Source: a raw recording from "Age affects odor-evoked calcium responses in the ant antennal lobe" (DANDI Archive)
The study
The authors image odour-evoked calcium signals in the antennal lobe of living clonal raider ants (Ooceraea biroi), about two weeks or two months old, to ask whether odour coding differs between nurse-like and forager-like ages. Ants received general odorants, alarm pheromones or paraffin oil solvent.

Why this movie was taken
It is one of many recordings in that collection, not chosen for what it shows. A 20-day-old worker was given 48% 4-methyl-3-heptanol, an alarm pheromone, triggered from 2.4 to 7.4 s. Orco-positive olfactory sensory neurons express GCaMP6s (brighter when calcium rises), imaged by two-photon in their axons in the right antennal lobe. Top row: mean of 4 planes 25-70 µm deep; bottom: 85-130 µm. Left: fluorescence, with separate contrast per row. Right: dF/F against the first 3 volumes (dark grey none, brighter a rise, black a fall). Up is lateral, right anterior, though the picture may be rotated or mirrored. 40 volumes, 1.21 s apart, 0-47.18 s; 0.385 µm per pixel. Only 8 of 33 planes are used, so some glomeruli are missed. Planes were aligned in x and y only: depth shifts can cause flicker or lobe-wide mottling, and bleaching slow dimming.

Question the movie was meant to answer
Does calcium in the olfactory axons change around the odour presentation, and if so where, when and for how long?

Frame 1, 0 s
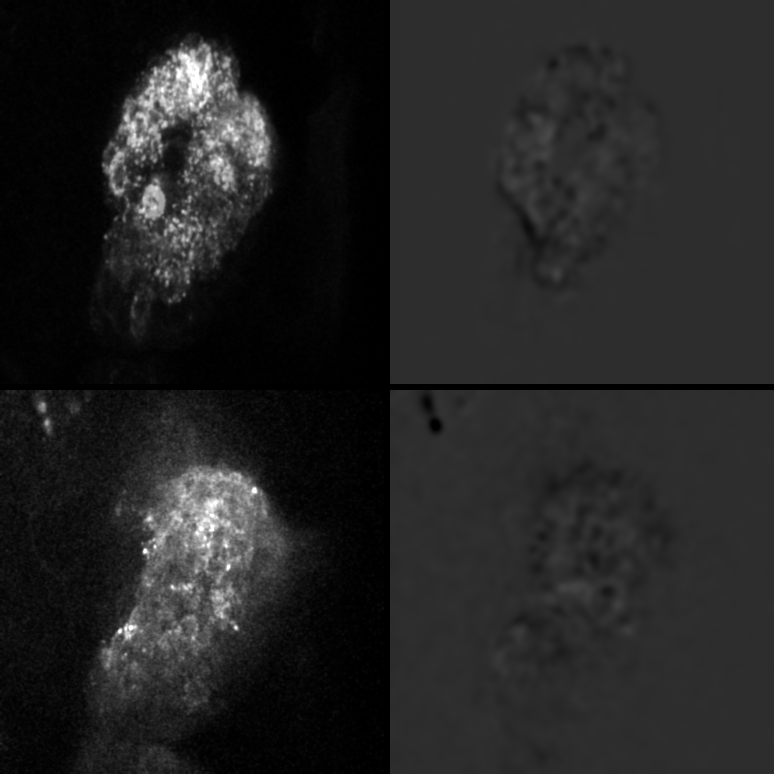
The antennal lobe is at rest, about 2.4 s before the odour trigger, and its sensory axons show no odour-like response. Each Orco-positive neuron in the antenna pairs the co-receptor Orco with an odorant receptor. In insects generally, neurons sharing a receptor converge on one glomerulus, and clonal raider ants have about 500 of them. Odour binding opens the receptor channel, spikes travel to the lobe, and calcium entering the axon terminals drives transmitter release onto projection neurons and local interneurons. GCaMP6s reports calcium in those terminals, so this is the input to the brain, not its output.

Resting GCaMP6s outlines packed, granular axon terminals in the shallower planes, including one compact bright glomerulus beside a dark core, which is probably tracts or neuropil without labelled axons. Deeper planes show more terminals, less sharply separated. Resting brightness could reflect indicator level, axon density or baseline calcium, so it does not identify active glomeruli.

The dF/F is nearly flat, as expected because this volume is part of its own baseline; the thin dark rim along one lobe edge fits slight movement. The test is whether 4-methyl-3-heptanol recruits a few glomeruli, as alarm pheromones did in earlier work on this ant, or many, and how long calcium stays raised.

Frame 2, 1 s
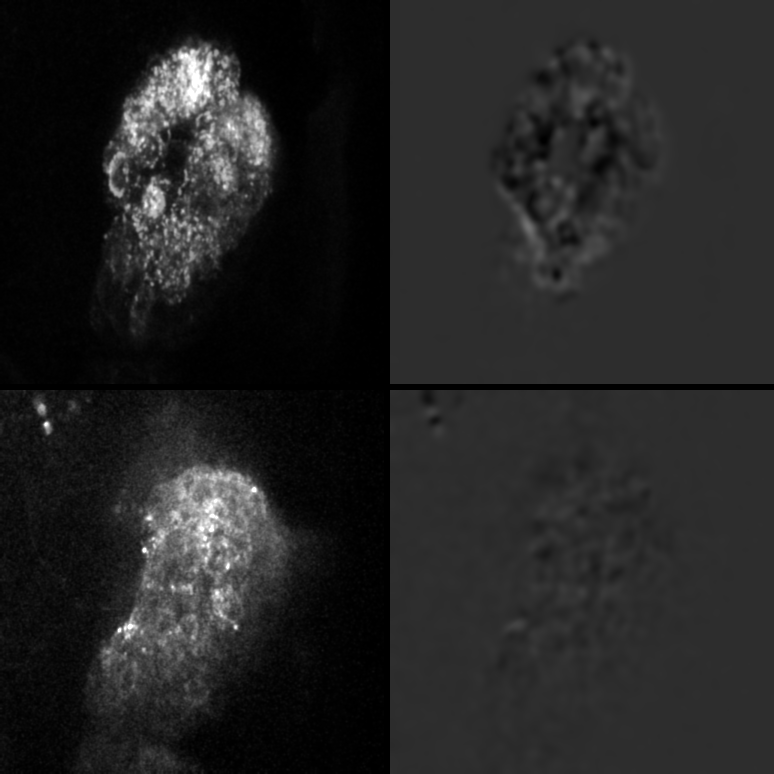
The odour has not been triggered yet, and the sensory axons still show no odour-like response; instead, the brain has probably shifted slightly in depth. In the shallower planes, small rises and falls in dF/F lie side by side around the unlabelled core, and the thin strip along the lobe edge flips from below to above baseline. Calcium entering the terminals of one receptor type should brighten a whole glomerulus, not produce paired losses and gains. The anatomy changes too: the compact bright glomerulus looks smaller and dimmer, while rings of terminals sharpen at the lobe edge and beside the core, as if a neighbouring optical slice had come into view.

Deeper planes stay nearly flat, perhaps because they were scanned after the movement or have fewer sharp edges. In a living ant, muscle activity or haemolymph pulses could nudge the brain this way. Spontaneous firing may be hidden beneath, so a convincing odour response must fill a glomerulus and outlast one volume.

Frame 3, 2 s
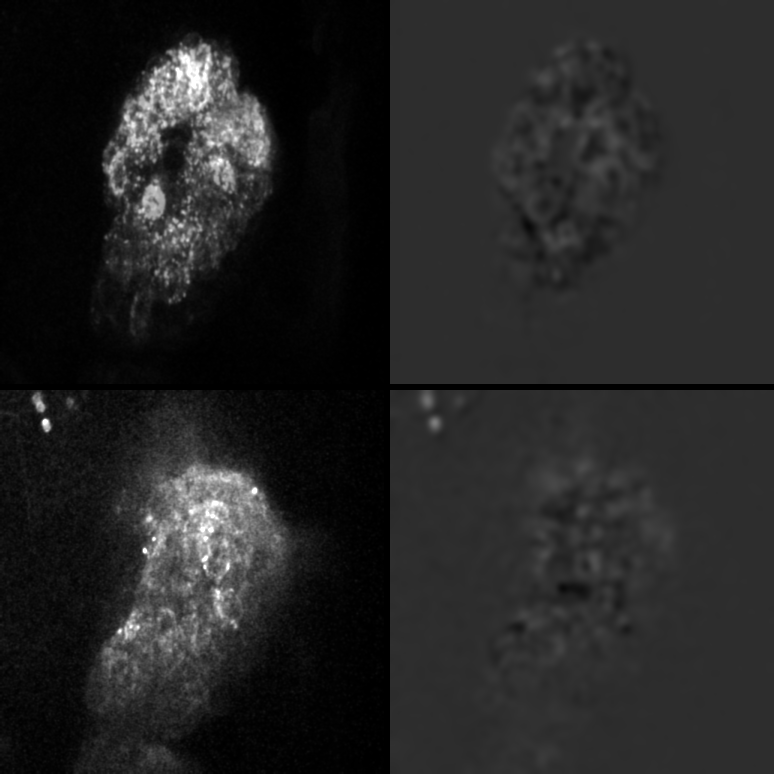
The odour trigger has only just opened, and the sensory axons still show no convincing response. The vapour must reach the antenna and open receptor channels, and spikes must then travel to the lobe, before calcium rises in the terminals. This volume is also the last of the three averaged as baseline, so a very early rise would be partly subtracted.

The brain probably moved back in depth. In the shallower planes, the compact glomerulus regains its size and brightness, a second sharpens across the unlabelled core, and the strip along the lobe edge reverses to below baseline. The deeper terminals now show similar paired gains and losses, which weakens my earlier idea that they have too few sharp edges to reveal movement. Bright bodies outside the lobe brighten too, which also fits a changed optical slice better than odour input. This jitter sets the noise level that any pheromone response must exceed.

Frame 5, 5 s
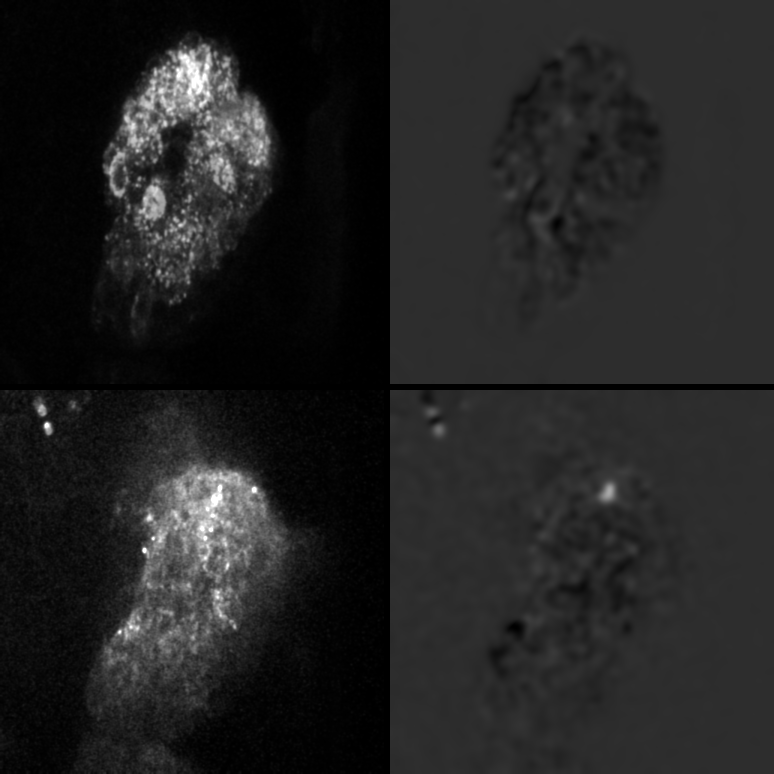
A small group of sensory axon terminals is probably starting to respond to the alarm pheromone. In the deeper planes, near the lateral end of the lobe, one compact patch rises faintly above baseline at about 3.6 s and strongly at 4.8 s, when raw fluorescence there is about 70% above rest. It is only about 6 µm across at half height, less than half the width of the glomerulus (about 14 µm) that answers the related ketone in another recording of this ant, so it is probably part of a glomerulus. Growth over two volumes, starting 1-2 s after the trigger, fits vapour reaching the antenna and spikes driving calcium into axons that probably share one receptor.

Movement remains the main alternative. The bodies outside the lobe now show paired losses and gains, and a patch in the opposite, medial part has darkened progressively. But the lateral patch is a gain without a matching loss, far above any other gain in the deeper lobe, while the axons around it keep their pattern. A second trial of this odour in the same ant gave only about a sixth of this rise here, so the response is not well repeated.

Shallower axons show only mottling, mostly slightly below baseline, so any response is sparse so far. Persistence will test it.

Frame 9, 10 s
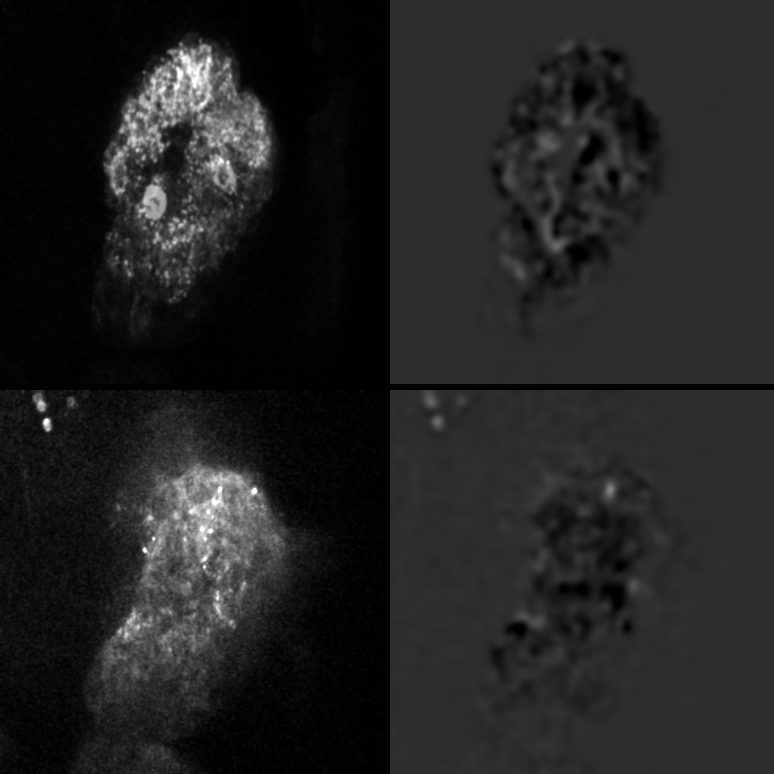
The candidate response in the deeper lateral axons is fading slowly but is still clear: the patch is near its peak at 6 s, drops to about 70% by 7.3 s while the odour is still on, recovers slightly at 8.5 s, and holds about 60% at 9.7 s, some 2 s after the trigger closed. If it is calcium, receptor adaptation or presynaptic inhibition by local interneurons could explain the early decline, and lingering vapour or slow decay of calcium and GCaMP6s the tail.

A second group of axons may be joining. At the anterior edge of the deeper lobe a small gain becomes visible at 8.5-9.7 s, about when the odour ends. It could be late calcium or terminals entering the slice.

The brain is probably also drifting steadily in depth. In shallower planes, gains and losses grow side by side, and the two compact glomeruli change from filled discs towards rings with dark centres. That fits slicing through a shell of sensory terminals around a poorly labelled core; in a hornet, single sensory axons enter the glomerulus through such an outer rim (PMC5469875). The V-shaped gain beside one glomerulus follows its border, next to a loss, so it is probably displaced tissue. Drift could also carry the lateral patch out of view, although the axons around it still keep their pattern.

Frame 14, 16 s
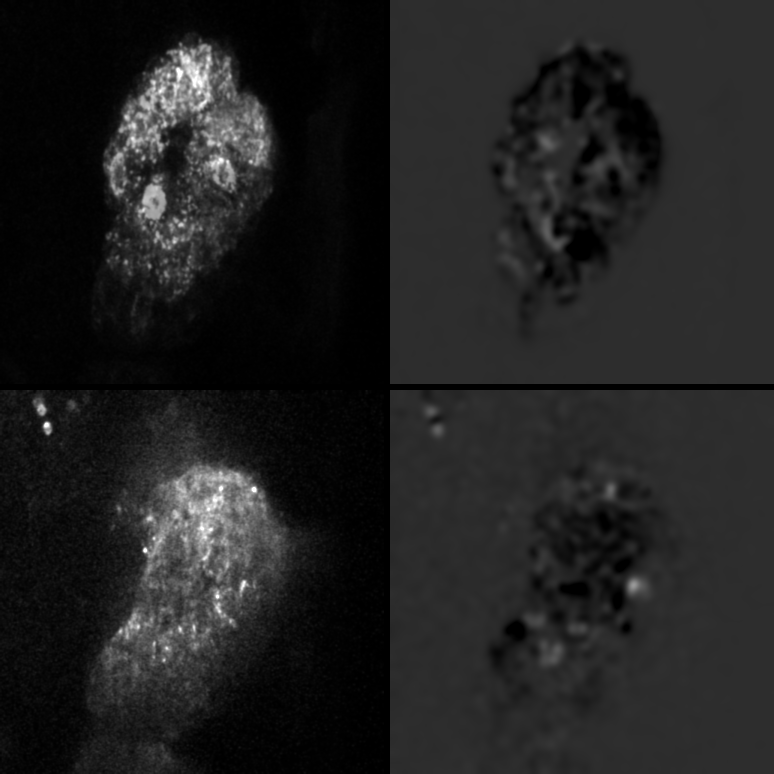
A second small group of deeper axons, at the anterior edge, may be giving a late calcium response to the alarm pheromone. Its gain grows steadily from about 8.5 s to a maximum near 14.5-16 s, when raw fluorescence in a spot 5-6 µm wide is about twice its resting level, while the axons around it dim slightly and keep their pattern. In fly sensory axons, many odour responses begin at offset or outlast the odour (PMC5960692), so lateness alone does not exclude calcium. A second trial of this odour in the same ant brightened the same place from about 10 s, though less. Drift carrying one bright strand into the slice remains possible.

The patch lies just outside a glomerulus that answers 4-methyl-3-heptanone, the other alarm pheromone, in a separate recording of this ant. That glomerulus is recognisable in this slice but does not brighten here, so the alcohol probably recruits different axons.

A ring-like gain in the medial half appears more abruptly, at about 13 s, and is probably displaced tissue.

The lateral candidate holds near 40% of its peak about 8 s after the odour closed. The ketone response in this ant takes some 12 s after closing to halve, so such a tail fits a slow response as well as movement.

Shallower axons darken further along the anterior edge and in a medial patch, probably through drift and bleaching.

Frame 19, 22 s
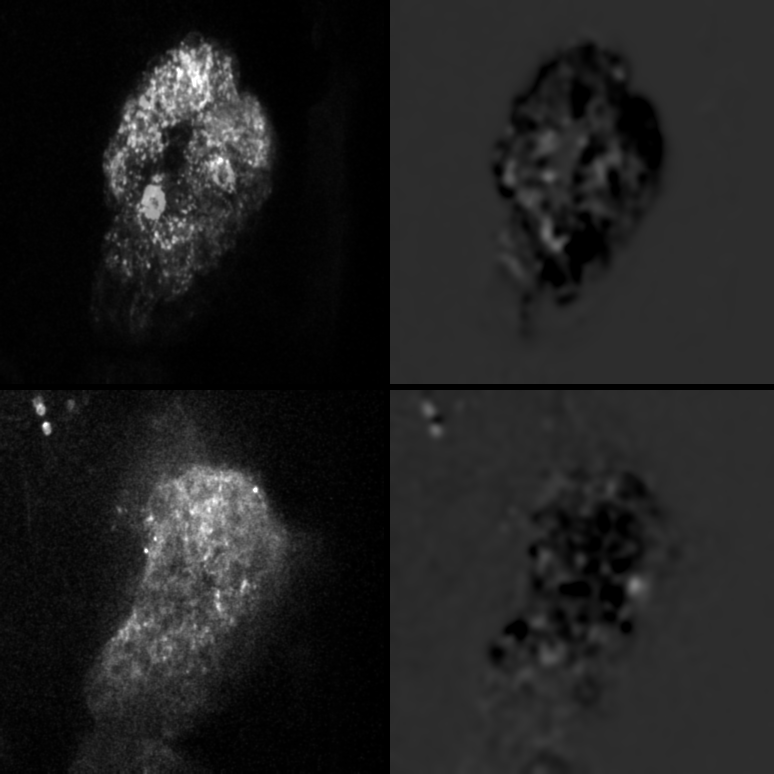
The sensory axons show no new odour-driven wave; the brain probably moved again in depth. From 16 to 19 s, gains in the shallower planes sink into an even, slightly dark field. By 21 s, scattered gains and losses reappear together around the unlabelled core and along the lobe edge, and they remain at 22 s. Terminals of many receptor types are unlikely to fire in unison some 13 s after the trigger closed, and the bodies outside the lobe change their paired pattern around the same time.

The lateral candidate in the deeper axons keeps declining, from about a third of its peak at 19 s to an eighth at 22 s. The later part of that fall overlaps the movement, so it does not date the end of a calcium response, but the gradual decline is what a slowly clearing response would also show.

The anterior-edge patch rides through the jump at about 80% of its peak. A gain that ignores a shift visible elsewhere fits lasting calcium in those axons somewhat better than jitter, though a lasting tissue displacement would also survive.

Losses widen anteriorly and medially in shallower axons and across the deeper lobe. Drift plus bleaching probably explains them; reduced firing cannot be excluded.

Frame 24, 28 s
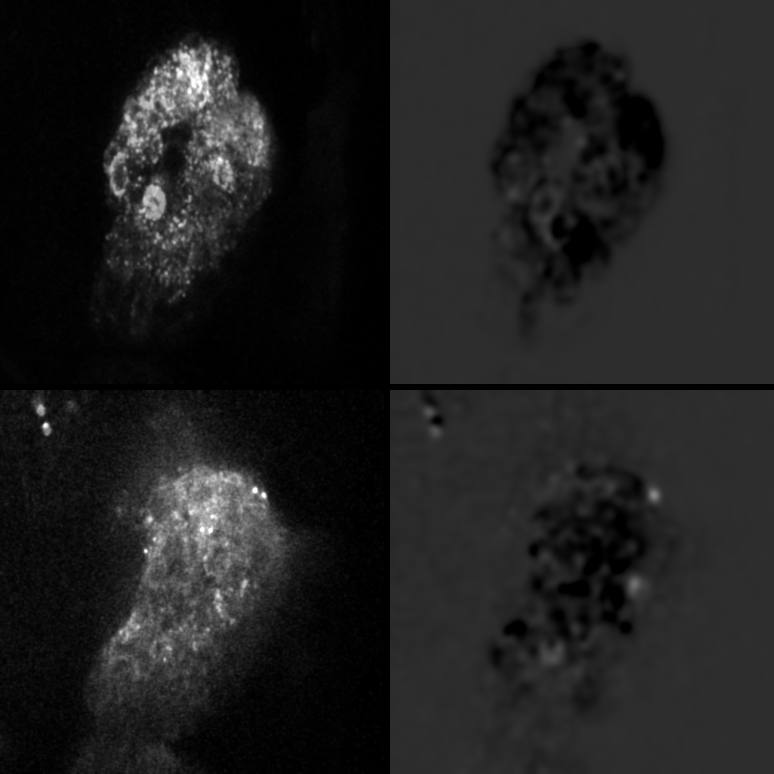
The sensory axons show no new odour-locked response about 18-20 s after the trigger closed; the slice is probably drifting again. In the shallower planes, scattered gains fade between 23 and 28 s. The compact glomerulus becomes more ring-like, with a matching ring in dF/F by 27 s, and another ring of terminals sharpens at the posterior edge. This again fits slicing through terminal shells around poorly labelled cores. The bodies outside the lobe swing toward losses at 27 s, as movement predicts.

A point only a few micrometres across appears at the deeper lobe's anterolateral border at about 25 s and persists, beside an already bright point. It looks too small for a glomerulus and is probably a bright axon swelling or granule entering the slice, although local calcium cannot be excluded.

The anterior-edge patch persists, slightly weaker, while the lateral candidate does not return. Broad losses remain, so fading gains here do not amount to odour-evoked inhibition.

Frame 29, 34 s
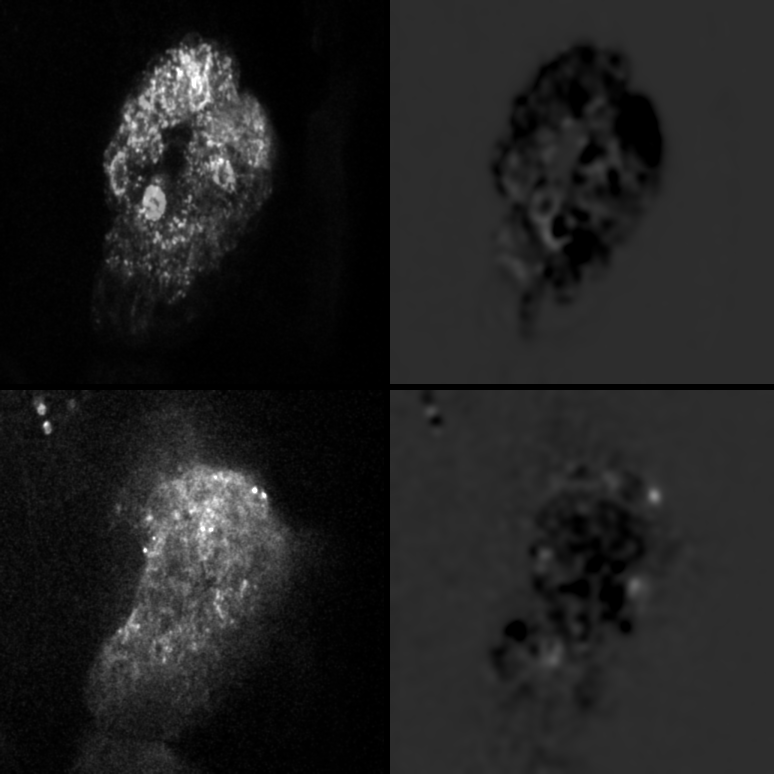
The sensory axons still show no new odour-locked response 20-26 s after the trigger closed, and the brain probably shifted in depth and came back. In the shallower planes, the ring-like gain at the compact glomerulus almost vanishes at 31 s, while the neighbouring medial loss shrinks and losses deepen at the posterolateral edge. By 33 s the earlier pattern returns. A reversal within about two volumes, across unrelated terminals, fits a muscle contraction or haemolymph pulse better than odour input. It also weakens my reading of one steady drift: brief shifts are probably superimposed on a lasting displacement.

The large anterior loss survives this excursion, so brief motion alone does not explain it. Lasting displacement or bleaching is likelier, though prolonged reduced firing remains possible. In deeper axons, the medial ring and anterolateral point persist without growing. The anterior-edge patch keeps fading and is now about half its peak, a slow fall that fits calcium clearing as well as tissue moving away. The lateral candidate does not return.

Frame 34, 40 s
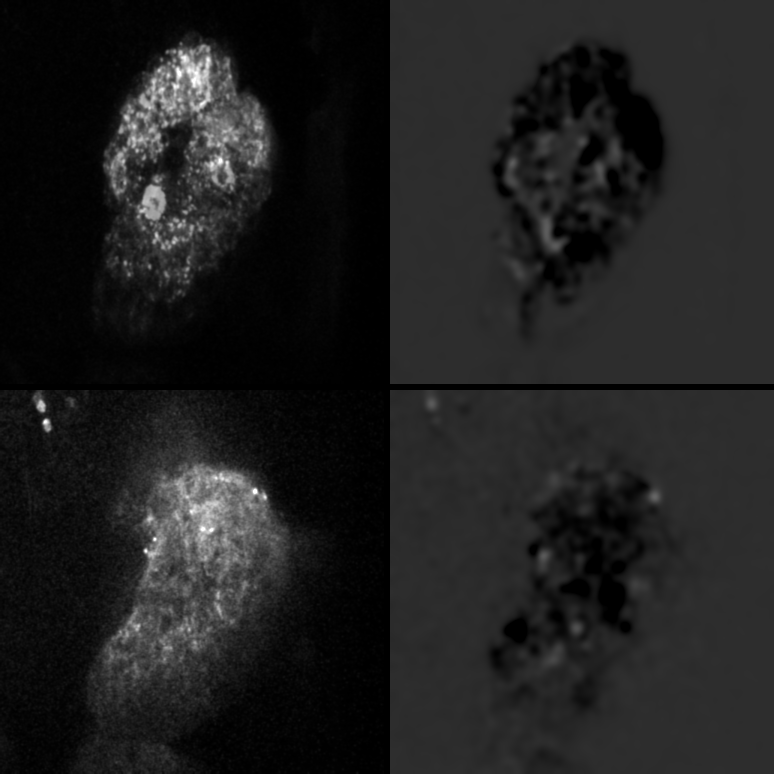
The sensory axons still show no new odour-locked response about 28-33 s after the trigger closed; the imaged slice is probably shifting again. In the deeper planes, the medial ring and anterolateral point weaken between 34 and 40 s, strands of terminals blur in raw fluorescence, and the bodies outside the lobe swing from losses toward gains. Joint fading of these unrelated structures fits tissue leaving the slice better than several receptor types falling silent together.

The anterior-edge patch falls too, to about an eighth of its peak, but it has been declining for some 20 s, so this movement can explain only part of its loss; slow clearance of calcium after a late response would look similar. A tiny medial gain at 40 s is too brief to interpret.

In shallower axons, losses spread through the lateral half, most clearly from 38 s, while the ring of terminals at the posterior edge loses its outline. Focus change, perhaps on top of bleaching, probably explains this, although reduced firing cannot be excluded. The early lateral candidate does not return.

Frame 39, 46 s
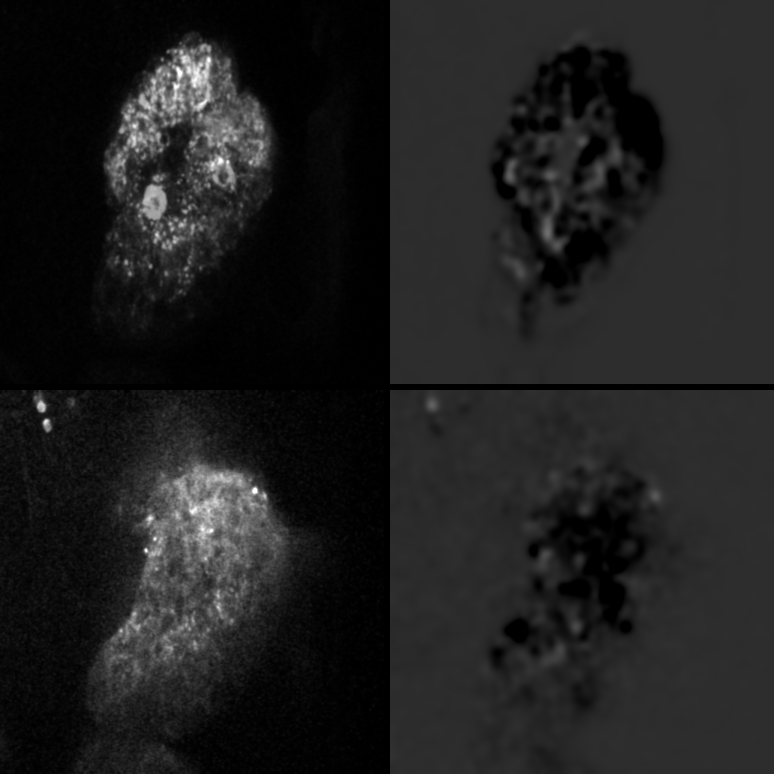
The sensory axons show no new odour-locked response in these volumes, 33-39 s after the trigger closed. In the shallower planes, gains around the unlabelled core and beside the compact glomerulus strengthen together with neighbouring losses at 44 s, relax at 45 s and partly return at 46 s. Such alternation across terminals of many receptor types fits small brain movements better than repeated calcium waves. The large anterior and medial losses hardly change, so a lasting shift, perhaps with bleaching, probably underlies them.

In deeper axons, losses merge modestly across the lateral half and the anterolateral point stays faint, which again suggests terminals leaving the slice. The anterior-edge patch is back near its resting level. Prolonged suppression cannot be excluded.

Two candidates for odour-evoked calcium therefore remain, both in deep axons: the lateral patch, rising about 1-2 s after the trigger and strongest near 5-6 s, and the anterior-edge patch, rising as the odour ends and strongest near 16 s. Movement obscures both durations. Solvent trials and depth-aligned repeats would be needed to confirm them; glomeruli in unseen planes may also have responded.

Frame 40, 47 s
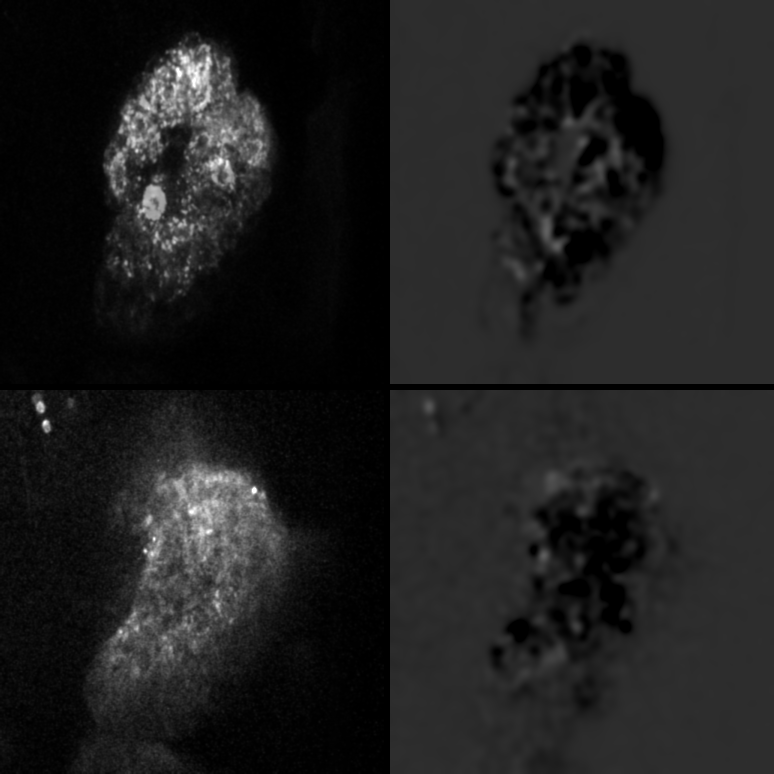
The sensory axons show no sustained new response in this last volume, about 40 s after the trigger closed; the deeper tissue has probably moved slightly again. A faint gain appears at the lobe's posterolateral border as strands of terminals sharpen there in raw fluorescence, while neighbouring losses deepen and merge and the anterolateral point weakens. One of the bodies outside the lobe also switches from loss to slight gain, so a shared shift in the slice explains these changes better than firing in one receptor type. Because the recording ends here, the border gain cannot be tested for persistence. It lies toward the same end of the lobe as the early candidate, but more than 20 µm from it, so it does not show a renewed response.

Shallower axons keep their large anterior and medial losses, with only small rearrangements around the unlabelled core. Both deep candidates, the early lateral patch and the later anterior-edge patch, have ended slightly below baseline along with the rest of the lobe, and neither is confirmed as an odour response.

